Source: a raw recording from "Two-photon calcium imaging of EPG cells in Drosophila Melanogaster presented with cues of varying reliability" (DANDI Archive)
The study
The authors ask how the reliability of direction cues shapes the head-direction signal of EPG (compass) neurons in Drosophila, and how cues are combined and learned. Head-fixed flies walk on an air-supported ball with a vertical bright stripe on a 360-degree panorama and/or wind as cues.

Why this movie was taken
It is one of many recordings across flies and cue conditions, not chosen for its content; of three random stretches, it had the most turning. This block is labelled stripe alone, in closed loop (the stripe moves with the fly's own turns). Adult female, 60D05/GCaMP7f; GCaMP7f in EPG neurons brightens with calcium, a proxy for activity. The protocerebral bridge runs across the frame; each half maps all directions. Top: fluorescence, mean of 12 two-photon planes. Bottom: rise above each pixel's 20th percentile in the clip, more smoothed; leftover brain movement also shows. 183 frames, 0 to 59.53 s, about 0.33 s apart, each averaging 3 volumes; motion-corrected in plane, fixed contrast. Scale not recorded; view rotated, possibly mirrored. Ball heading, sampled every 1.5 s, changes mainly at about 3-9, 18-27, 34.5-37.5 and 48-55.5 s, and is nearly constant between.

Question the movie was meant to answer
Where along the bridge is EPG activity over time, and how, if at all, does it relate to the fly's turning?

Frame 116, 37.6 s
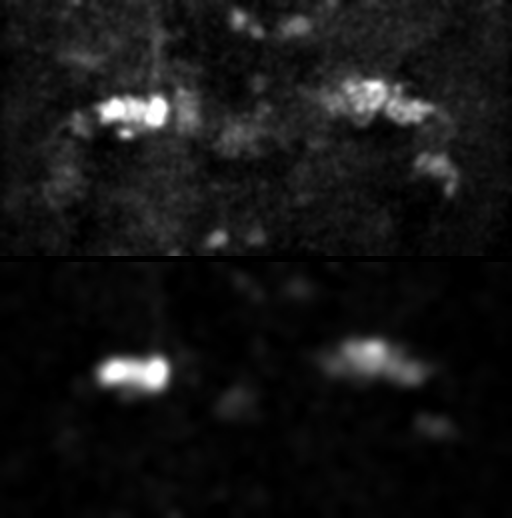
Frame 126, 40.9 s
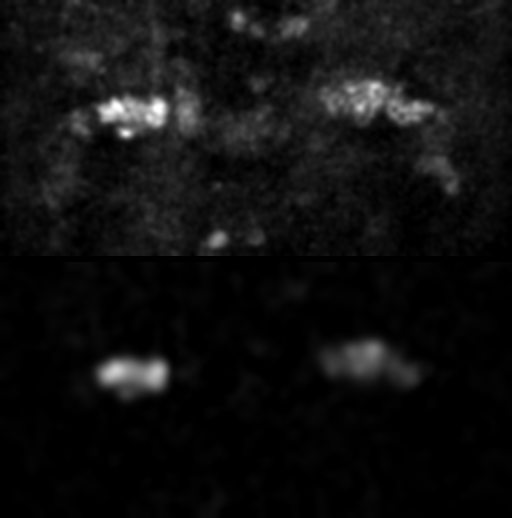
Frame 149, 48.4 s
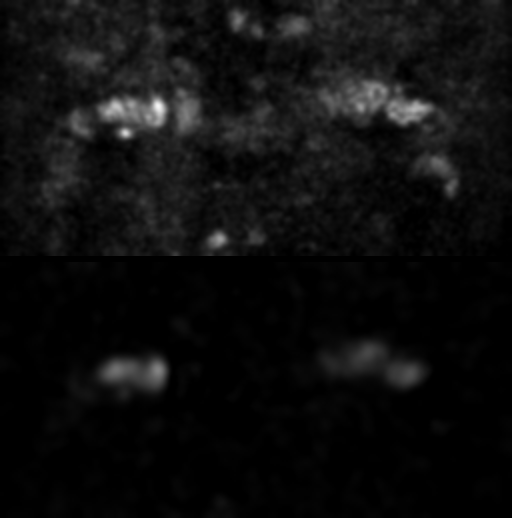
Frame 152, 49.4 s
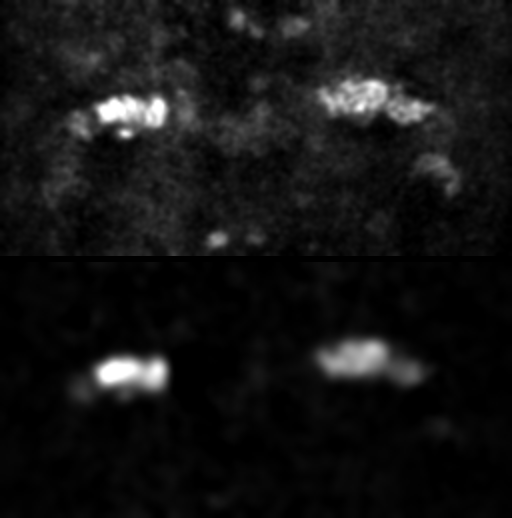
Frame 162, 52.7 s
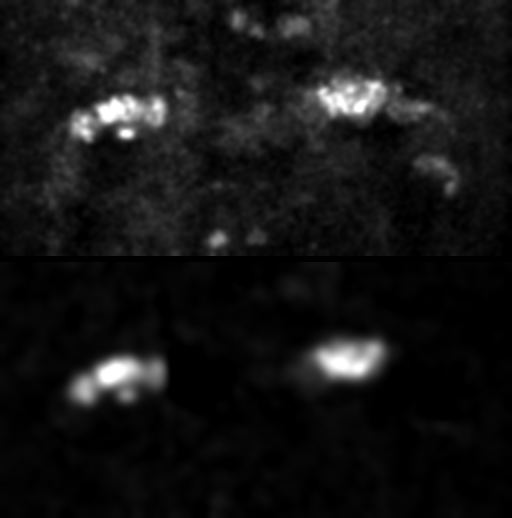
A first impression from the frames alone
Faint paired seam activity appears twice beside a strong main EPG bump, near the stripe direction the seam first represented. Seen: at 37.6 s, and again around 50.7-51.7 s (clear at 51.0 s), a weak spot appears at the innermost glomeruli and at the opposite outer end together, with the main bump bright elsewhere. These two sites carried the bump at 0 s. Heading is near 2 degrees and near 23 degrees, close to its starting value. Known: broad inhibition is expected to suppress a second bump. Inference: the stripe may still weakly drive the neurons it was matched to earlier, a trace of an old stripe-to-bump offset. Against it, heading stays at 1 degree to 48 s but the spots are near baseline by 39.3 s, so stripe position alone is not enough; high overall drive or recent turning may also be needed.

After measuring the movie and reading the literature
Brief second spot opposite the compass bump
In one minute of recording from one fly, a faint second spot of compass activity appeared three times far from the main one, in both halves of the bridge at once, for about a second or less; why it appears is not settled.

The fly's compass is expected to carry one bump of activity. In this clip a faint second spot appears beside it. At 37.3-38.6 s and about 51 s, with the bump mid-half, the innermost left glomeruli and the outer right end light together. They belong to the same part of the compass map, as their co-variation shows, so this looks like EPG activity rather than noise.

The spot is real in 2 of 2 reported events: 31-57% above baseline, 7-13 SD above a quiet stretch, about 10-17% of the bump, with background, registration and the glomeruli between nearly unchanged. A search of all 183 frames flagged these and one more episode at 7.5 s. There the places are swapped: bump at the seam, weak pair mid-half, though by the next frame it merges with a moving bump. All 3 episodes lie 135-180 degrees from the bump.

Could processing make it? Averaging 12 planes cannot light two matched sites in opposite halves together, and the spot shows in the plain fluorescence panel as well as the baseline-subtracted one. Averaging 3 volumes (0.33 s) could blend two bump positions in one frame, but less easily in three in a row. The excerpt (549 of 918 volumes) hides most earlier history, so what mapping existed before is unknown.

The cause is open, and one test went against me. I had linked the spots to turning. Among 17 strong-bump frames the seam spot is in 2 of 12 turning and 3 of 5 still frames. The first event follows a turn rather than coinciding with it. The same test favours the first reader: 5 of 10 frames near the starting heading, 0 of 7 away from it. Yet only 2 events underlie these frames, and they share a bump position. Against a stripe trace, the spot is gone by 39.3 s with the stripe unmoved and the bump only a fifth lower, and the swapped episode is at another heading. I put a lapse of competition at 45% and a second stripe mapping at 35%; neither is shown.

Elsewhere, 1 of 5 movies clearly has two bumps (fly 35, one episode in a fast turn), larger and perhaps a jump with a calcium tail. One is unresolved: 3 or 27 flagged frames depending on alignment. Three show none at the main threshold.

The source paper fits one peak per time point, and the passages searched mention no second. Two key older papers could not be opened, so "not found in print" reflects a limited search. What is needed is frame-rate heading over long recordings, scoring second peaks by stripe angle with bump position held fixed, and with the stripe dark.

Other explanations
(a) Stripe input through an earlier or second mapping (first reader), about 35%, raised after the new test. For: of the 17 strong-bump frames, the spot is in 5 of 10 with heading within 45 degrees of the start and 0 of 7 farther away; these are autocorrelated frames from 2 events, with heading interpolated between 1.5 s samples, so suggestive only. Against: it is gone by 39.3 s with heading unchanged and L110 about 20% lower; the start heading was paired with the seam for only about 3 s; the reversed episode is at about 73-105 degrees (modulo 360), mid-half. A second mapping could explain that too. "Opposite the bump" and "same stripe angle" are confounded in the 2 seam events.
(b) Whole-bump excursion within one 0.33 s average, about 12%. Against: the spot spans up to 3 successive strong frames and glomeruli between stay low. More plausible for frames 24-26, where the bump was moving, and for fly 35, where a jump plus calcium tail at the old site is hard to exclude, though both sites are strong from frame 144.
(c) Axial motion, bleed-through or display, under 5%. Neighbours, background and registration are quiet, but there is no activity-independent channel to exclude a small axial part.

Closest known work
Nearest opened: PMC12321575 (passages), same dataset: one bump with plastic ER inputs and shifting stripe offsets; no second peak found. PMC9729112 (opened, passages): bump amplitude rises with rotation speed, partly via ExR2 dopamine, and over-learned fixed headings give irregular ER-to-EPG weights in the model; compatible with uneven stripe mapping, no second bump found. PMC11365315 (opened, passages): ring model with averaging or winner-take-all, saying that with two stripes compass neurons align with one; differs as a two-cue model. PMC12724720 and PMC11349202 (opened by keyword): no relevant match. PMC9584540: abstract only, networks with several bumps. PMC4704792 and PMC7753972 not openable; that bumps can jump or flip with two matching landmarks is recalled, not tested. Left as new, at most: a weak, about 1 s, bilateral second spot with a single stripe, seen in 3 episodes of one clip.

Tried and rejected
Tests the claim needs. Spot above noise, bilateral, not motion or tail: run, passed. Threshold and alignment robustness: run; main clip stable (4 of 183 frames with or without alignment at 0.1), rec_15982000 not stable. Turning: run, against for the seam events (2 of 12 against 3 of 5). Over all flagged frames at threshold 0.1 turning holds for 3 of 4 in the main clip (base rate 31%), 12 of 15 in fly 35 (base 57%) and 3 of 3 in rec_15982000 (base 33%), but these are a few runs of neighbouring frames, and at the loosest threshold it is 5 of 9, 27 of 41 and 7 of 22. Heading: run, 5 of 10 against 0 of 7, only 2 events. Drive alone: rejected (frames 152-155). Stripe angle alone: rejected (frames 121-149). Could not be run: stripe dark, ellipsoid body imaging, single-volume timing, frame-rate ball heading, bump position held fixed across many stripe angles. Blank movies are weak evidence of absence, since the half-to-half alignment is coarse in some.

